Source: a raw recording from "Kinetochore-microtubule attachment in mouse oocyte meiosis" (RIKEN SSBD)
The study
The authors ask how the stability of kinetochore-microtubule attachments is regulated in space and time during meiosis I in mouse oocytes, looking at Aurora B/C kinase, PP2A-B56 phosphatase, BubR1, Cdk1 and the stretching of bivalents (paired homologous chromosomes).

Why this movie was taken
It is one recording from a set of oocytes expressing 3mEGFP-PP2A-B56ε, with or without monastrol, a kinesin-5 inhibitor that generally prevents a bipolar spindle. The file name says monastrol, but the set mixes both conditions and this oocyte's treatment is not recorded. Left panel: confocal fluorescence, maximum projection of 25 planes 1 µm apart; green is the fusion, magenta is not named and marks chromosomes or kinetochores. Right panel: transmitted light, middle plane only. Field 30 µm, 0.068 µm per pixel. 44 frames about 15.1 min apart, 0 to 647.6 min; the stage at the first frame is not recorded. Nine frames are missing and black. Whole-field jumps are probably microscope re-centring. Images are smoothed, gamma 0.8, with one fixed contrast per channel, so a weak channel can show mostly background; bleaching is uncorrected. Depth is lost in the projection.

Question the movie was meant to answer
Where is PP2A-B56ε relative to the magenta-marked structures, and does its location or amount change over time?

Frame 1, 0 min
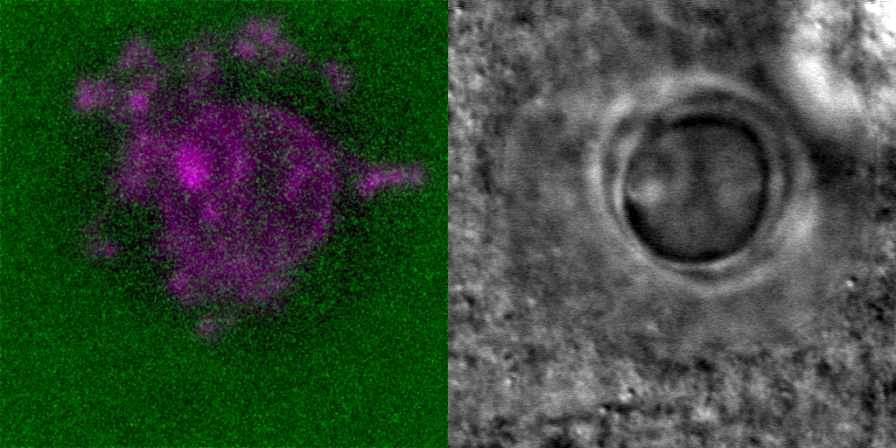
This mouse oocyte still appears to be in prophase I, with its nucleus, the germinal vesicle, intact. Granular cytoplasm surrounds a smoother nucleoplasm, which holds a sharply outlined sphere about 10 µm across, the size expected of the large nucleolus. The magenta marker coats this sphere and forms clumps and a short strand beyond it, so I read it as chromatin, much of it wrapped around the nucleolus as in many fully grown mouse oocytes. The brightest patch may be clustered pericentromeric heterochromatin.

PP2A-B56ε shows no focus on the chromatin. Its weak signal is spread through the cytoplasm and dips around the chromatin, suggesting that the nucleus largely excludes it, although some of this haze is background.

When meiosis resumes, Cdk1 normally drives nuclear envelope breakdown, chromatin condenses into 20 bivalents, and microtubules build a spindle and capture kinetochores. Aurora B/C phosphorylation destabilises those attachments; PP2A-B56, recruited partly through BubR1, opposes it. The movie asks whether the phosphatase reaches kinetochores as the oocyte progresses, and when. If monastrol is present, a monopolar spindle would limit bivalent stretching, but this oocyte's treatment is unknown.

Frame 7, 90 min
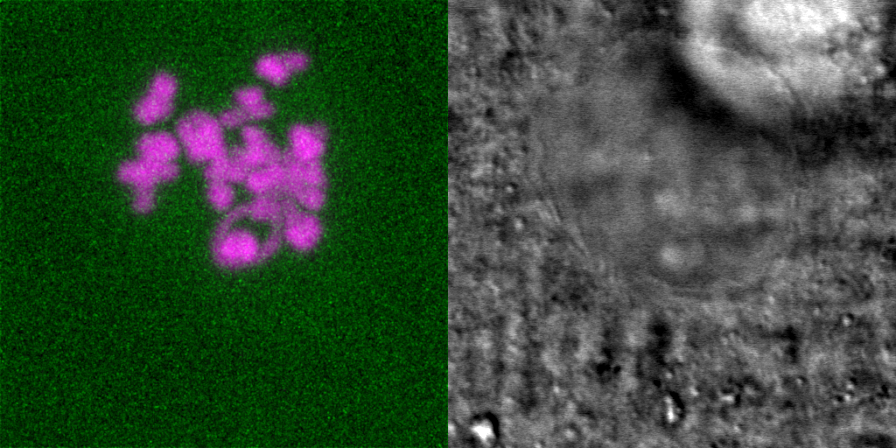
The oocyte has resumed meiosis and has either just broken down its germinal vesicle or is doing so now. The nucleus stays intact for the first 30 min; by 60 min the chromatin has drawn into coarser masses while the nucleolus remains sharply outlined. The abrupt step comes between 60 and 90 min, when the nucleolus disappears and the chromatin becomes compact, bright bodies, probably bivalents, some overlapping in projection. Rising Cdk1 activity probably drives this, with condensin compacting the chromosomes and phosphorylation dismantling nucleolus and envelope. A faint boundary and granule-poor zone persist, so organelles have not yet filled the nuclear space.

PP2A-B56ε reverses its distribution: it no longer dips around the chromatin but is now brighter between the bivalents than in the surrounding cytoplasm. This supports the earlier reading of nuclear exclusion and suggests that the envelope is now permeable. An organelle-poor space probably holds more soluble phosphatase per volume, though some could bind to forming microtubules. It forms no clear kinetochore foci, although strong chromatin signal could mask weak ones. One thin chromatin loop may be a ring bivalent or a trace of the perinucleolar shell. Nothing yet reveals spindle shape or treatment.

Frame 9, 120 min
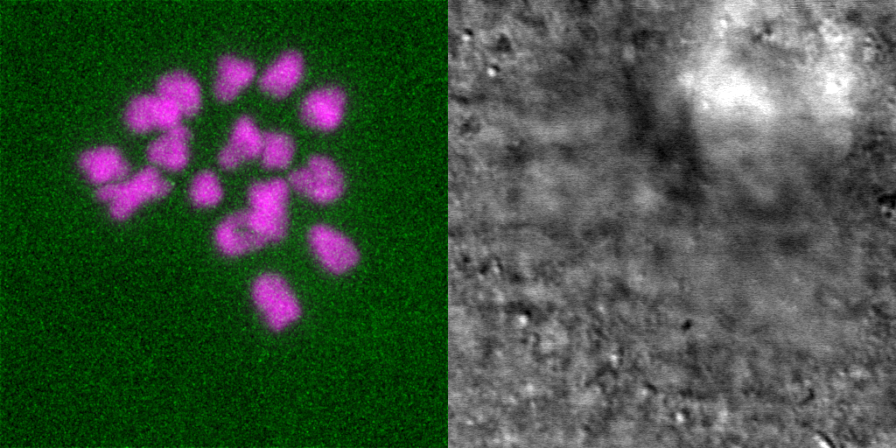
The oocyte is now probably in early prometaphase I: the bivalents finish separating from one another and move outward. The tangled masses resolve into roughly 16 to 18 compact, smooth-edged bodies, close to the expected 20 with some overlapping, and the group widens from about 14 to 19 µm. The nuclear outline, faint at 105 min, is no longer traceable by 120 min, so the envelope has probably come apart.

In other mouse oocytes, a growing microtubule ball carries chromosomes to its surface at this stage, which could explain the spreading, although microtubules are unlabelled here and some bodies remain central in projection. The loop becomes a thick closed ring by 105 min, then largely closes, favouring a condensing ring bivalent over a perinucleolar trace.

PP2A-B56ε remains diffuse. One pale speck beside a bivalent is too isolated to count as a kinetochore focus. No axis or single pole is evident, so treatment stays unknown.

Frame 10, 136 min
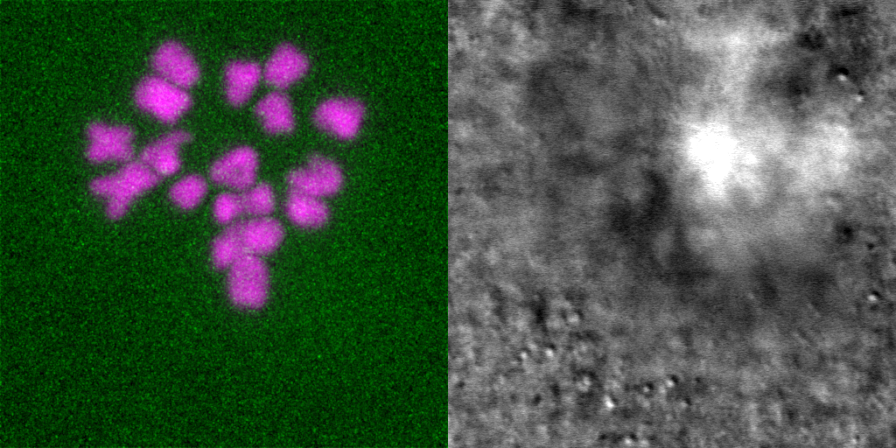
The oocyte remains in early prometaphase I, with its bivalents being rearranged but not yet gathered onto a plate. The outward spreading has stalled: the group stays about 18 to 19 µm across, and two outlying bivalents now lie roughly 2 to 3 µm closer to the others. Most of the rest shift only slightly, with one cluster almost unchanged. Local, uneven movement like this would fit early lateral contacts with microtubules, or motors moving individual chromosomes, though drift or rotation in depth could also contribute.

About 18 or 19 bodies can now be told apart, which supports 20 bivalents with overlaps. They partly surround an open central gap, which could be a microtubule ball viewed in projection, but that is a guess.

PP2A-B56ε is still mostly diffuse, with no paired foci on the bivalents. The earlier pale speck is still faintly present at the inner tip of the same left-hand bivalent, where a second bivalent now touches it, so it may be a real local deposit. It is barely above the noise. Any general kinetochore pool is absent or below detection, and nothing yet distinguishes bipolar from monopolar assembly.

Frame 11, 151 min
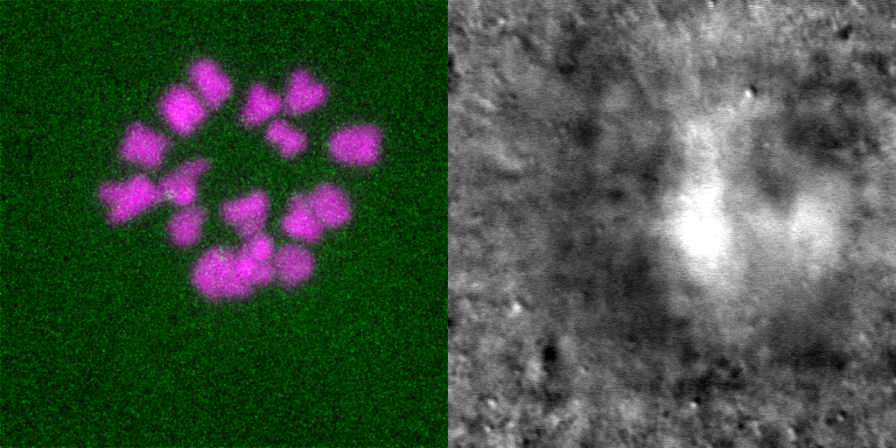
The bivalents are rearranging from a scattered group into a ring around an open centre, still in prometaphase I. After allowing for a shared shift of about 2 µm, the lowest bivalents draw in toward the rest by roughly 2 µm, while a central one moves outward, so the gap widens as the group shortens from about 18 to 16 µm. In other mouse oocytes, chromosomes move along the surface of a spherical spindle into a prometaphase belt (PMC12457643). This arrangement would fit, and modestly strengthens the microtubule-ball idea, but a monopolar array or rotation in depth could also give a ring in projection.

PP2A-B56ε remains mostly diffuse, but the speck where two left-hand bivalents meet is now clearly above the noise, and fainter specks appear on the lowest cluster. These could be the start of kinetochore recruitment. They are too few and weak to be sure. Treatment stays unknown.

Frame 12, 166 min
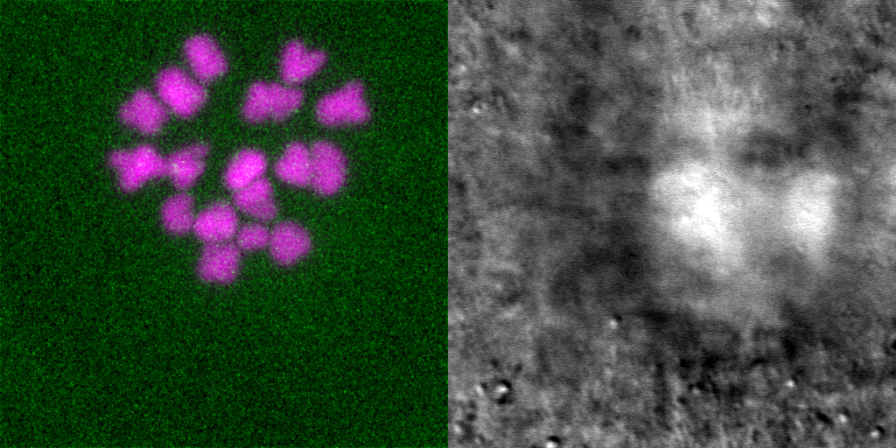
The bivalents are still being rearranged one by one in prometaphase I, and the ring is not tightening into a belt. After allowing for a shared shift of nearly 2 µm, one upper bivalent moves inward by about 1.5 µm to lie against its neighbour, and a central one moves roughly 1 µm into the gap. The lowest cluster opens into separate bodies. The group stays about 17 to 18 µm across, so this is reshuffling rather than congression. Such independent motion would fit motors and unstable, mostly lateral microtubule contacts, though tumbling in depth could also contribute. It weakens my earlier belt reading, since the gap has become smaller and less ring-like. The bivalents remain plump, with no common axis of stretch.

PP2A-B56ε is still mostly diffuse. The pale speck persists between the same two left-hand bivalents, making local enrichment there more credible, though overlap hides which of them carries it. The specks in the lowest cluster are no longer clear, while weak ones appear on the upper right. General kinetochore recruitment is not evident, and treatment stays unknown.

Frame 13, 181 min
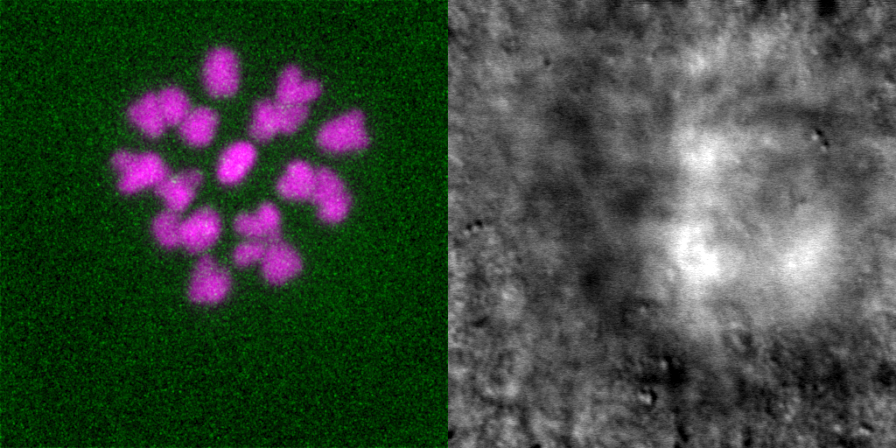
The oocyte is still in prometaphase I, and its bivalents keep trading places without congressing. After allowing for a shared shift of just over 1 µm, two central neighbours separate: the brighter oval moves away by about 1.5 to 2 µm and now stands alone in the middle. At the upper left, a bright body appears to resolve into two overlapping bivalents, one of them about 2 µm further inward, bringing the count to roughly 19. Most others keep their neighbours and the group stays about 17 µm across. Short, uncoordinated steps like these fit unstable attachments, which high Aurora B/C activity would favour, although rotation in depth could contribute. The plump bivalents still show no shared axis of stretch.

PP2A-B56ε stays mostly diffuse, but the pale speck persists where the two left-hand bivalents touch. Random noise is therefore unlikely, and it may be one kinetochore or another local deposit. Much fainter specks on several other bivalents are now more frequent than chance would give, so weak recruitment may be starting more widely. Treatment stays unknown.

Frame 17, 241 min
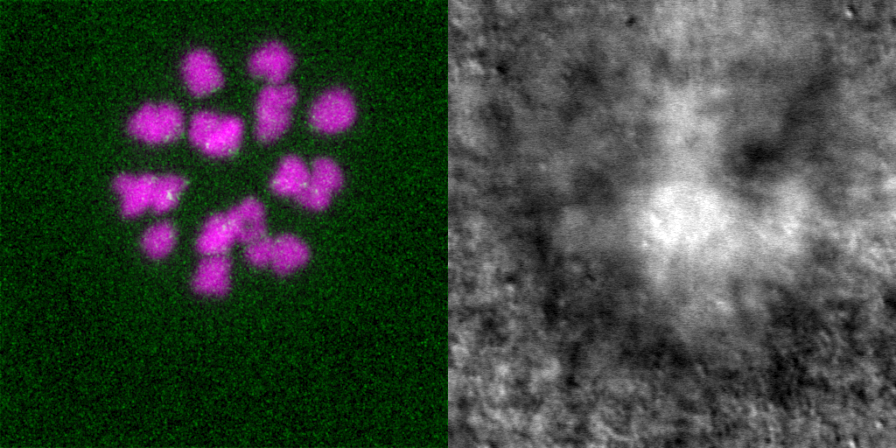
The oocyte is still in prometaphase I, but PP2A-B56ε is now starting to accumulate on several bivalents. At 211 min, faint specks lie at the edges of a few; by 241 min, small puncta also mark the upper central pair, the right-hand pair and the lower central cluster. The brightest deposit is the persistent one, where two left-hand bivalents overlap, which supports my reading of that speck as real localisation without showing which bivalent owns it. BubR1-dependent kinetochore recruitment could explain this, and would counter Aurora B/C phosphorylation, but there is no separate kinetochore marker and many bivalents still lack foci.

The bivalents still have not congressed. The bright central oval moves back against its upper neighbour, while another bivalent leaves the lower left to join the lower central cluster, re-forming a central gap. The group narrows only slightly, to about 16 to 17 µm. Several puncta lie on gap-facing sides, as kinetochores facing a central microtubule array might, but this does not identify a monopole. Without a shared axis of stretch, treatment stays unknown.

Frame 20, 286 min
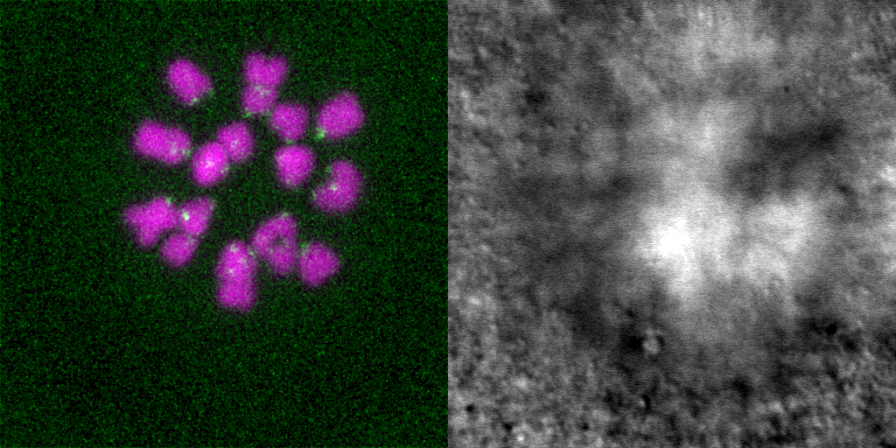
PP2A-B56ε keeps accumulating on the bivalents, and its foci now mark most of them. At 271 min, two puncta sit along the inner edge of the upper-left bivalent; by 286 min, clear foci lie on the inner edges of the upper-right, left and lower bivalents, and several line the concave inner face of the right-hand one. The brightest stays where the two left-hand bivalents meet. Discrete, sometimes paired puncta make kinetochore or pericentromeric recruitment the likely explanation, probably partly through BubR1.

Most foci face the centre of the group, as expected if both homologous kinetochores of a bivalent point toward a central microtubule array. With no congression or shared axis of stretch about 3 h after nuclear breakdown, a monopolar spindle becomes more plausible. However, another oocyte of this set shows a similar inward-facing ring about 3 h after breakdown and later stretches its bivalents, so the arrangement alone does not prove treatment.

The bivalents shuffle locally, with overlapping ones separating, while the group stays 16 to 17 µm across. A hole opening in a lower bivalent fits a ring joined by two crossovers, perhaps turning face-on.

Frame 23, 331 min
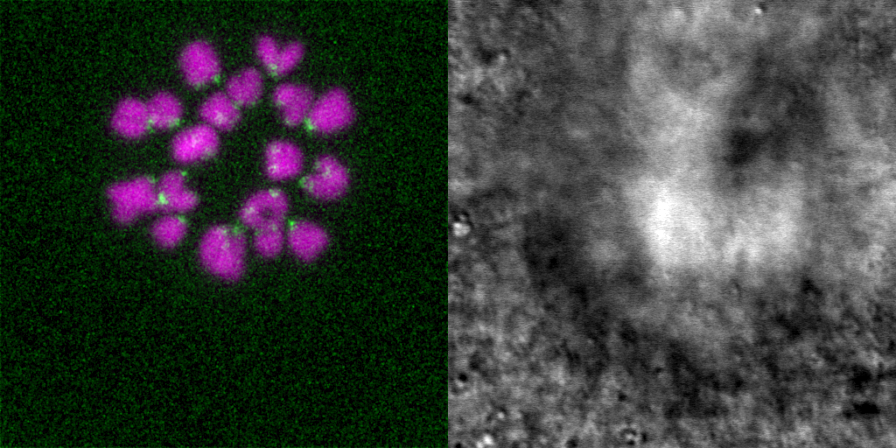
PP2A-B56ε is concentrating further on the bivalents, and its distribution now looks more clearly like kinetochores or pericentromeres. Foci on the upper-right and lower-right bivalents, and at the junction of the left-hand pair, are brighter and jut beyond the chromatin, as expected for mouse centromeres, which lie at chromosome ends. Because uncorrected bleaching would dim them, the gain probably reflects continuing recruitment.

Some bivalents show two foci on the same side, most clearly the central-right one along its gap-facing edge; on the left, the outer member of the pair has a weaker focus beside the bright one at the junction. This suggests that both homologous kinetochores point inward instead of pulling apart. About 4 h after nuclear breakdown, still with no plate or shared axis of stretch, this strengthens the case for a monopolar array, though depth is lost and treatment remains unproven.

The bivalents space out locally and overlapping ones separate, while the group stays 16 to 17 µm across. The lower bivalent keeps its hole, supporting a ring, and carries foci at two points.

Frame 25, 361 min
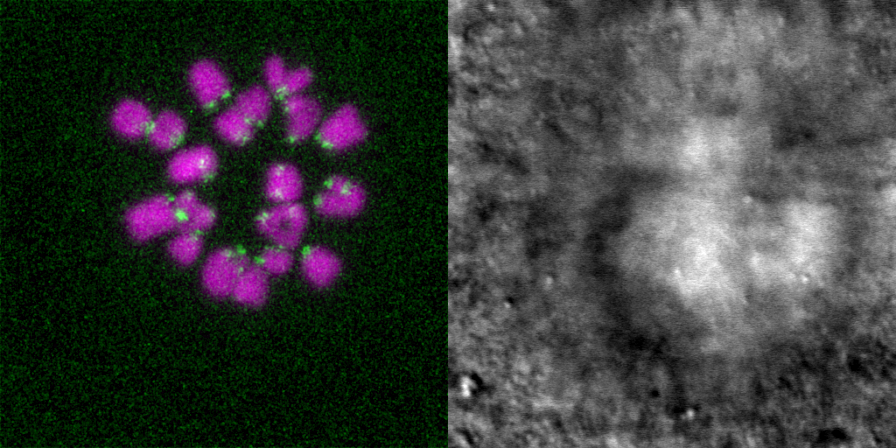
PP2A-B56ε is still accumulating at the inward-facing ends of the bivalents. Its foci are now clear on nearly all of them and brighter on most, despite uncorrected bleaching. The uppermost bivalent resolves two foci side by side at its inner end, the right-hand one carries about three along its inner side, and the V-shaped one has its focus at the vertex, with its arms pointing outward. Telocentric mouse chromosomes held with both homologous kinetochores toward one centre should look like this.

Pulled toward opposite poles, each bivalent would instead stretch between foci at its two ends, as bivalents do in two other oocytes of this set. Nearly 4.5 h after nuclear breakdown, this makes a monopolar array the leading interpretation. An unpolarised microtubule ball could look similar, since the spindle is unlabelled, and treatment remains unproven. Checkpoint signalling at poorly attached kinetochores could keep BubR1, and with it the phosphatase, in place. Work reviewed on mouse oocytes instead proposes that PP2A-B56 accumulates with time, independently of tension (PMC7072534).

The bivalents still shuffle locally: the bottom body resolves into two overlapping bivalents and the leftmost moves outward by roughly 1 µm. The group stays about 17 µm across, without congression.

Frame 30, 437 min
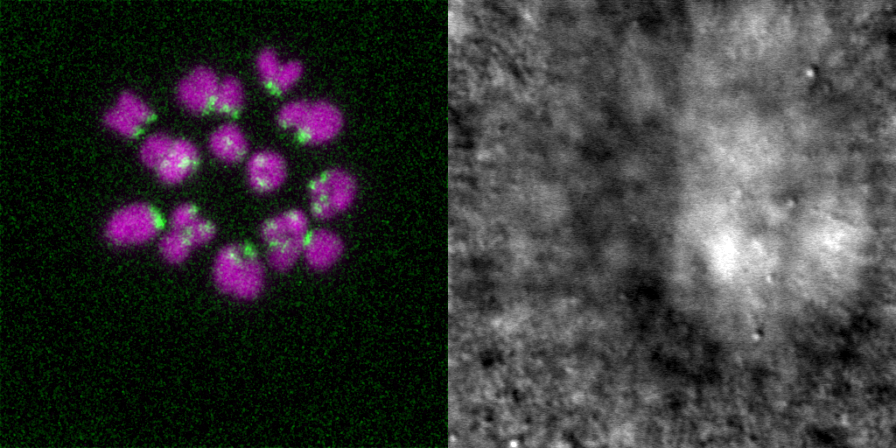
The oocyte remains in prometaphase I nearly 6 h after nuclear breakdown, with PP2A-B56ε retained and still accumulating at the inward-facing ends of its bivalents. The summed signal of the foci rises by roughly 40% over this interval, despite uncorrected bleaching. As the left pair separates, its brightest focus stays with the outer bivalent, at its inner tip, beside a second, weaker one: probably its two homologous kinetochores, both facing the centre.

The V-shaped bivalent keeps its focus at the vertex throughout, and two central bivalents carry foci within their outlines, probably because they are seen end-on. This persistent rosette further supports a monopolar array, without proving treatment. Neighbours shift by 1 to 2 µm and several overlap, leaving about 14 resolvable bodies, but the group stays about 17 µm across, with no plate or separation.

PP2A-B56ε therefore accumulates without visible bivalent stretching. Low tension could favour this, but a time-dependent rise in Cdk1 activity, acting through BubR1, is another possibility, as proposed for mouse oocytes (PMC7072534).

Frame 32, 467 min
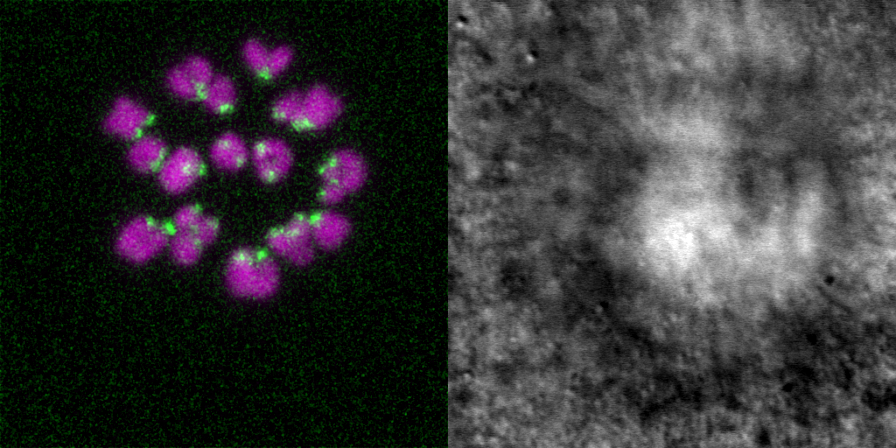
The oocyte is still held in prometaphase I, about 6.3 h after nuclear breakdown, and the bivalents keep their PP2A-B56ε foci turned inward even as they change neighbours. The clearest test is the inner-left body, which resolves into two bivalents about 2.5 µm apart, each with foci on its inward-facing side. The bottom bivalent now shows two foci roughly 1.5 µm apart along its upper edge, as expected if both homologous kinetochores face the centre.

The right-hand bivalent and the outer member of the lower-right pair each move about 1.5 µm, but the group remains 17 to 18 µm across, without a plate or bipolar stretch. Microtubules therefore probably constrain the bivalents' orientation and distance while letting them slide around a shared centre, consistent with a monopolar array; rotation in depth could contribute.

Overall, the foci still gain, by about 10% in summed signal, so recruitment has slowed but not stopped; bleaching probably hides part of it. The phosphatase's continued presence has not been enough to produce alignment here.

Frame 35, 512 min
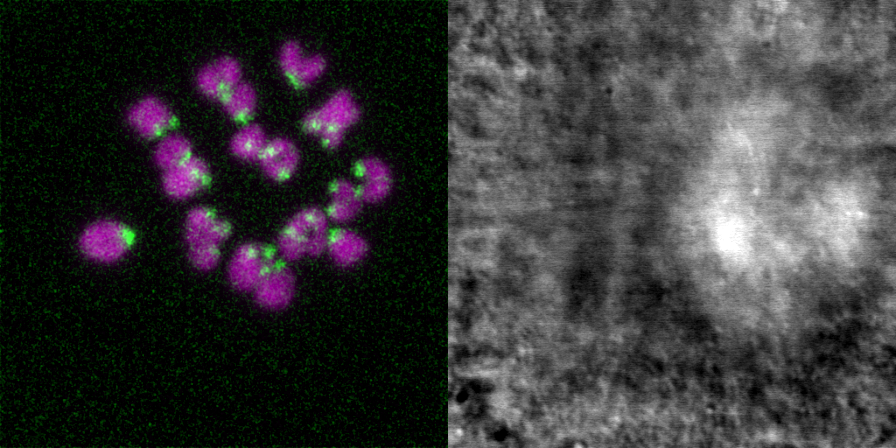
The oocyte is still in prometaphase I about 7 h after nuclear breakdown, but one bivalent is being displaced outward from the rosette. The lower-left bivalent moves away from its neighbour, their separation growing from about 3.4 to nearly 7 µm. It moves fastest in the first 15 min, then slows. Its bright PP2A-B56ε deposit goes with it and still points toward the group, so the kinetochore end trails. That favours pushing on the chromosome arms, perhaps by growing microtubules or chromokinesins, over a kinetochore-led pull toward an outer pole. It fits a monopolar array, though movement in depth could contribute.

Apart from this outlier, the group stays about 17 to 18 µm across. The right-hand and bottom bodies each resolve into two bivalents with inward-facing foci. PP2A-B56ε foci keep gaining slowly, by a little over 10% in summed signal. Part of this may come from overlapping kinetochores being resolved, and bleaching remains a caveat in the other direction. No homologues have visibly separated, so anaphase I has not begun.

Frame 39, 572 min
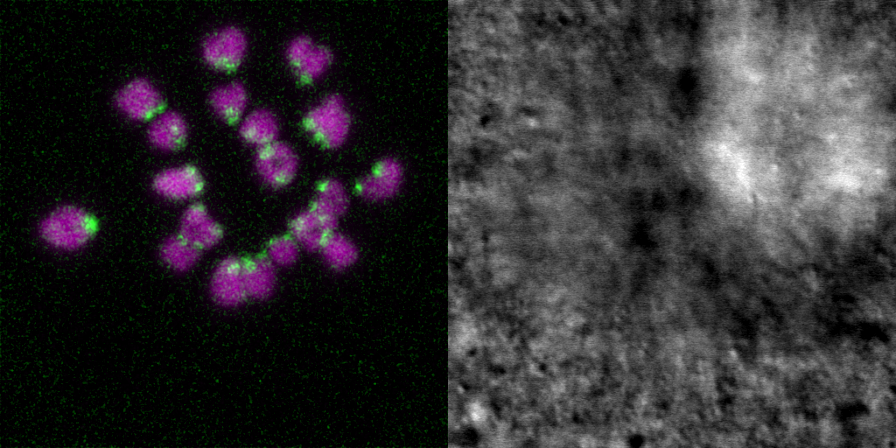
The oocyte is still in prometaphase I about 8 h after nuclear breakdown, and forces around the shared centre keep moving single bivalents outward, not always for good. The lower-left outlier holds its distance from the group until 557 min, then takes another step of roughly 1.5 to 2 µm. Its PP2A-B56ε-marked end still trails, again favouring push on the arms. The upper-left bivalent also moves out, its gap from its neighbour rising from about 2 to nearly 5 µm by 557 min, but falls back to about 3 µm by 572 min. Outward push opposed by kinetochore pull toward one centre would explain such reversals, though movement in depth could contribute.

Overlaps open, so about 19 bodies are resolved in a group now about 19 µm across. This near-full bivalent count, without plate or separation, argues that homologues remain joined, probably with the spindle checkpoint restraining APC/C. PP2A-B56ε stays inward-facing. Its foci level off at about 527 to 557 min and are dimmer at 572 min, but the diffuse signal drops in the same frame, so a change in imaging depth may explain that step rather than release from kinetochores.

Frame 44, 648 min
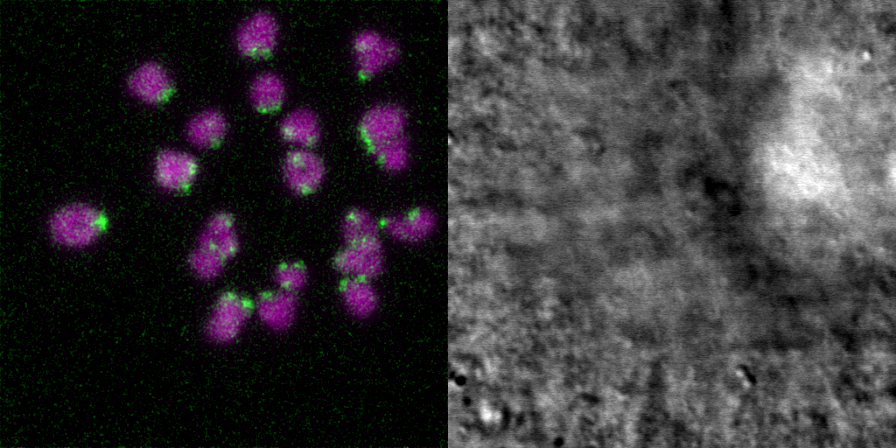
The oocyte ends the recording still in prometaphase I, about 9.5 h after nuclear breakdown, and its rosette of bivalents has expanded. The group, excluding the outlier, grows gradually from about 19 to 22 µm in its longest dimension. The upper-left bivalent moves out again, the bottom pair separates, and the central gap widens. Lengthening microtubules or stronger push on chromosome arms could drive this, though flattening in depth could also broaden the projection. The outlier stays roughly 7.5 µm from its nearest neighbour.

PP2A-B56ε remains on mostly inward-facing ends. Its foci fluctuate without net gain and are dimmer at 648 min, including on bivalents standing alone; bleaching, depth or partial release could each explain that. One central ring-shaped bivalent carries foci at opposite ends, about 2 to 2.5 µm apart, without obvious elongation; it may be seen end-on.

About 20 bodies are resolved, matching the bivalent count and arguing that homologues remain joined. They are still only about 3 µm long. PP2A-B56ε therefore moved from diffuse to kinetochore or pericentromeric without visible alignment. A monopolar array, as monastrol would cause, remains the best explanation. An unpolarised spindle ball, as in oocytes lacking the kinesin-5 KIF11, which form no bipolar pole arrangement (PMC12457643), cannot be excluded, and treatment is unproven.

